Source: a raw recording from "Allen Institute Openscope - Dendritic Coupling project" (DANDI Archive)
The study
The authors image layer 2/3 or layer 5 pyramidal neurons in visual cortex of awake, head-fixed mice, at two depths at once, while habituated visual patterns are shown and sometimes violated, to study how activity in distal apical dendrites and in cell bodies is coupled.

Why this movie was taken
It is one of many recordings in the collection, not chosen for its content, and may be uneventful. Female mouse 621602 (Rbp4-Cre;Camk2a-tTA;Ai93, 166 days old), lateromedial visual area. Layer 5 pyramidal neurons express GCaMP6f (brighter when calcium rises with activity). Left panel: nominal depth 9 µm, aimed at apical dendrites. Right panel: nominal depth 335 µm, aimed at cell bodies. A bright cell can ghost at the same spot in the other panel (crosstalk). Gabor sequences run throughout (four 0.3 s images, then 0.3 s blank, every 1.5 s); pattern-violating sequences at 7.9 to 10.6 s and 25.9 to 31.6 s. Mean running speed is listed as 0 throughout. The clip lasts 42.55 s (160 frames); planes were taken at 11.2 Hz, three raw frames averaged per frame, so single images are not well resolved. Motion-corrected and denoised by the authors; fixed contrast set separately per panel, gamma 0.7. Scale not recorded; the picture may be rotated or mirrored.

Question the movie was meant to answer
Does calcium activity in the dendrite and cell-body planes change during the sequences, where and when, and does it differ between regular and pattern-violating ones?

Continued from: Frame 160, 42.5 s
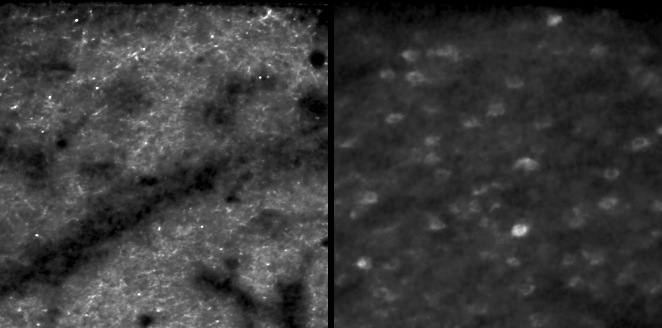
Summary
Layer 5 pyramidal neurons collect local input near the soma and, as other work shows, much feedback in the apical tuft. Back-propagating spikes and local dendritic spikes can both raise tuft calcium. Here GCaMP6f reported sparse firing: most somata stayed dim rings while a changing few flared and usually cleared calcium within about a second. Some tails were longer, as in the crescent-shaped central soma after its 19.8 to 20.6 s activity.

Tuft activity was briefer and confined to separate branches. One branched segment lit near 7.0, 9.6, 13.6, 16.6 and 19.3 s, each time with the tissue-edge soma, and a far-edge branch lit at 20.6 s. The broadest tuft events accompanied somatic flares near 9.4, 13.6, 20.6, 31.3 to 31.6 and 34.5 s, mostly fading within half a second to a second; smaller ones came at 27.3 and 28.4 s. Both depths were mostly quiet at 18.7 s despite continuing images. The last seconds brought separate somatic bursts with no clear joint tuft response.

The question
Partly answered. Calcium clearly changed at both depths: compare the quiet frame at 18.7 s with 9.6 s (branched segment, tissue-edge soma) and 31.6 s (arched branch and separate segments, far-side soma). In related recordings with this design, only the fourth image of a sequence is altered (PMC10860604), so a response should come late. Late tuft activity, from 0.9 to 1.8 s after sequence onset, was on average about 2.6 times larger in the six violating sequences than in the 22 regular ones, while somatic activity was about equal (1.2 times). The tuft difference is only suggestive: it borders on chance (about 3 to 7% of relabelled sequences do as well), and it rests mainly on the first and last violating sequences, near 9.4 and 31.6 s. Regular sequences held events as broad, near 13.6, 20.6 and 34.5 s. The same measure gave 1.3 and 0.3 in two other recordings, one from this mouse in another area and one from another mouse. No consistent violation effect is shown. Coupling is plausible, but no soma was traced to its tuft.

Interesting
1. All five flares of the tissue-edge soma from 7.0 s on came with the same branched tuft segment, which had no other clear event. They probably belong to one neuron whose bursts invade its tuft. Confidence is moderate, because common input fits too. Tracing in a z-stack or sparse labelling would test this.

2. The far-side soma flared at 31.6 s with the arched branch and its string of segments, but an equally strong flare at 2.4 s left those branches dark. Either some bursts fail to reach the tuft, or the later match was chance or shared input. Confidence in the mismatch is high, in its cause low. Imaging a traced trunk between the two would decide.

3. After 13.9 s the branched segment was back near baseline by 14.7 s, while the tissue-edge soma stayed bright past 15.5 s. Tuft and soma may differ in calcium load, clearance or continued spiking. The difference is clear, its cause uncertain, since they may be different cells and the soma nearly saturates the display. Raw fluorescence with simultaneous electrical recording of one traced cell would test it.

